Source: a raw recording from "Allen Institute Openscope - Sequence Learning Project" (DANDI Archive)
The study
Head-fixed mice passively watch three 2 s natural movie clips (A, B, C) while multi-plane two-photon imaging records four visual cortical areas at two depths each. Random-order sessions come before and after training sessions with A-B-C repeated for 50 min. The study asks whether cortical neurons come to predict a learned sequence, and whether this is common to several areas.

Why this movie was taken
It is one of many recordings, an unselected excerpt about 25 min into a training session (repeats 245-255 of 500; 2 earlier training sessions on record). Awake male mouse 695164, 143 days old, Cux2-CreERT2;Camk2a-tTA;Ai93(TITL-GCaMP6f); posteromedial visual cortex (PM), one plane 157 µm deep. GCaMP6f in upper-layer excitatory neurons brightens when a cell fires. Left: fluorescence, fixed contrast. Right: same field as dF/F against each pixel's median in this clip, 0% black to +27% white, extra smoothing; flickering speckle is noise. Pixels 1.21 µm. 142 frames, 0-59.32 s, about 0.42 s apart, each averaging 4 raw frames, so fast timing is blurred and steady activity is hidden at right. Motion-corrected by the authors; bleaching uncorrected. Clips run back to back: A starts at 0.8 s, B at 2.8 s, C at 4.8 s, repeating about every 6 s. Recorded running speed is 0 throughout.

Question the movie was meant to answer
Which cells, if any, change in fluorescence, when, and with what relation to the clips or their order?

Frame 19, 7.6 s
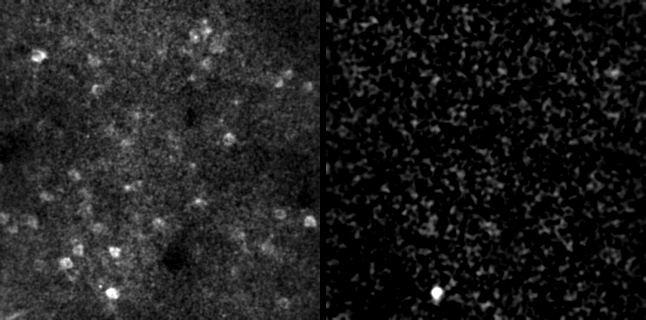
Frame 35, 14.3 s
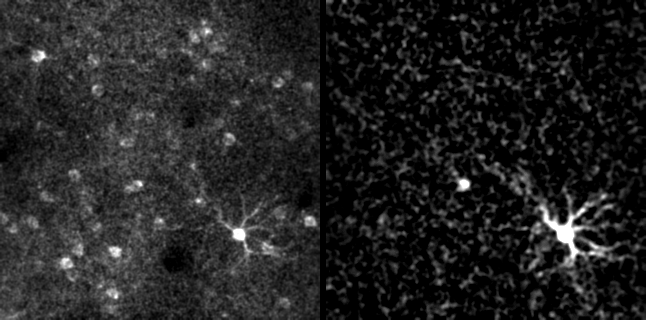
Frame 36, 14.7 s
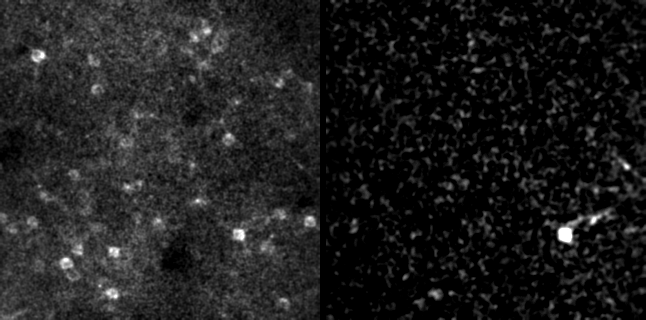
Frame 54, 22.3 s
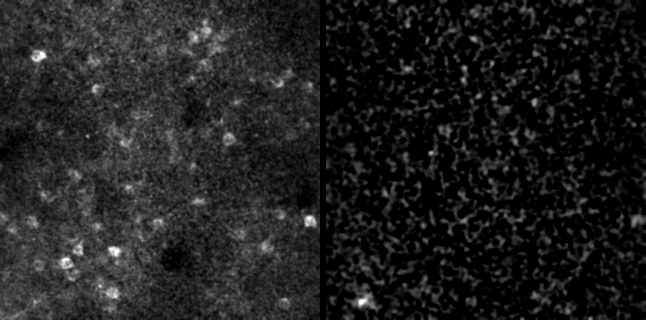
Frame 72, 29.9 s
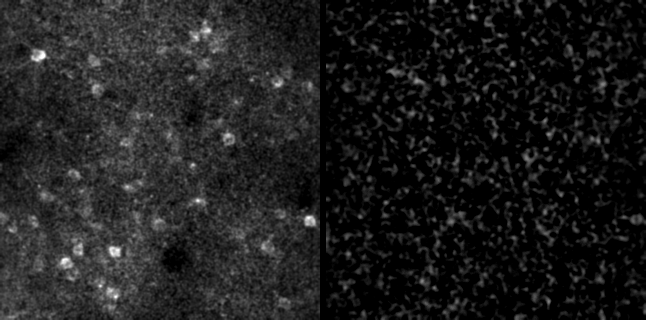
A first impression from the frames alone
Dendrite-like processes light at most A-to-B changes, on two repeats starting just before B. The notes record these two processes lighting together at 8 of 10 A-to-B changes (for example 2.9, 8.8, 14.7, 26.9 and 38.7 s) and little elsewhere. They skip 20.8 and 56.8 s. On two repeats the signal begins up to 0.3 s before B. Joint lighting and convergence suggest branches of one cell outside the field (inference). Established knowledge: dendrites can carry local or back-propagated calcium signals, and feedback targets superficial dendrites. Late-A content, dendritic input or anticipation of B would all look alike because B always follows A. This is the best candidate here for a signal that leads a learned transition, but it does not demonstrate one.

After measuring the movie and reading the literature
Unseen neuron's branches flash at one movie moment
In one mouse watching three film clips in a fixed order, several fine branches, probably of one nerve cell whose body is out of view, flashed together around the end of clip A on 8 of 10 repeats; whether this is a response to clip A or a learned forecast of clip B cannot be decided here.

What cannot be decided comes first. In fixed A-B-C order the end of A and the moment before B coincide, so this movie cannot separate a response to clip A from anticipation of B. The random-order clip of the same field did not settle it.

What is seen is solid for this one minute. Three clear thin branches and a faint fourth at the right edge flash at 8 of 10 A-to-B changes (z 6-12), with one miss and one marginal event. None of 19 other clip changes exceeds z 1.5. The effect survives choosing branches on half the cycles and testing on the rest, and is over three times the largest value at 400 other positions. Motion, brightness and saturation do not explain it. Averaging four raw frames could push a B response into a frame stamped before B, but not into one that ends before B.

The branches act together and converge beside a vessel, while two nearby somata stay flat and a burst in one leaves them dark. A single neuron with its soma outside the imaged slice is inferred, not shown. Early signal appears on 4 of 8 repeats; the other 4 show no clearly pre-B frame.

Other days weaken any simple account. Before training, in random order, only 1 of 9 ends of A exceeds z 4 (when C follows); responses as strong as those here would practically never look so weak. A small late-A excess (spatial p 0.007-0.035) fades when that event or the running period is removed, and an equal excess precedes B. After one training session, 0 of 10 changes respond, although an equal event would be z about 15. But that day the whole field shows no clip-locking above shuffle, so silence there is not specific to these branches. A slightly different depth is also possible.

Locking itself is ordinary: 9 other patches in this movie and 17 and 10 patches in two other mice lock to clip moments, against at most 1-3 under shuffled timing. Brief movie-fields in AM-PM (PMC10619982) and time-precise, gain-unstable episodes in V1 (PMC8397750) are in print. What remains new is a single dendritic example in PM.

I hold late-A content with variable gain at about 55% and learned anticipation at about 20%. Native-rate averages over all 500 repeats, with the same session's 20 min random block split by what follows A, would decide.

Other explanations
1. Learned anticipation of B, about 20%. For: rise before B on 4 of 8 repeats; strong only after 2 earlier training sessions, and absent in the pre-training clip and after 1 session. Against: order is fixed, so B is confounded with late A; the day-142 absence is field-wide. Not excluded.
2. Response to the cut or to B onset, about 12%. For: peaks sit at the cut; with start-stamped frames the fitted onset is within 0.06 s of B; 4 of 8 repeats show no clearly pre-B frame. Against: frames 21 and 78, unless the display clock is off.
3. Local dendritic or feedback input without somatic firing, about 10%. No soma is imaged, so it cannot be tested; joint lighting of all branches makes it less simple.
4. Artefact, under 3%. Motion, brightness, saturation and neighbour bleed were measured and rejected.
Data preparation: averaging 4 raw frames can smear a post-B response into a frame stamped before B, but not into one that ends before B. Smoothing and the dF/F panel cannot create branches locked to one phase. The one-minute excerpt can exaggerate reliability: 10 of 500 repeats are seen. The day-136 and day-142 planes are nominally 6 um deeper, so thin branches could be partly missed; a partial match at 39.6-40.0 s on day 142 (r 0.28-0.31) hints that they are still in view.

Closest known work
Nearest, PMC10619982 (opened, passages): LGN, V1, AM-PM and hippocampus under a repeated movie; 97% of AM-PM units movie-tuned, with an AM-PM example of a field <=66 ms. Same: brief reproducible activity at a movie moment, including PM. Differs: electrode spikes, one movie, no dendrites, no sequence training. Left as new: only one dendritic example in PM during A-B-C training.
PMC8397750 (opened, passages): V1 L2/3 GCaMP6s; sparse episodes precise in time, unstable in gain over weeks. Same: timing precise while strength changes between days. Differs: V1 somata; our change is to near silence.
PMC8397766 (not opened, abstract): V1 natural-movie responses drift over sessions.
PMC10849505 (opened, passages): V1 L2/3 trained on ABCD gratings; elevated activity at an omitted element after training, and pre-sequence ramping already present at baseline. Nearest to the anticipation reading, with the controls missing here.
PMC10860604 (opened, passages): OpenScope V1 distal apical dendrites and somata under pattern violation. Differs: no PM, no clip-locked single arbor in the passages read.
PMC6974354 (not opened, abstract): V1 L5 tuft signals widespread and strongly coupled to the soma.

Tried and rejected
Motion, global brightness, saturation (none). In-plane neighbours (240,235) and (310,222) as parent (inactive). Selection bias (held-out cycles a check, spatial null). Repeat at A-to-B on day 142: 0 of 10; best weak matches there fall during B (39.6-40.0 and 27.8 s). Using the day-136 late-A excess as proof of late-A content: withdrawn, it is not robust and a before-B excess is as large. Exact onset by kernel fit: limited by 0.42 s frames and stamp convention. Failed scripts at checks were redone.

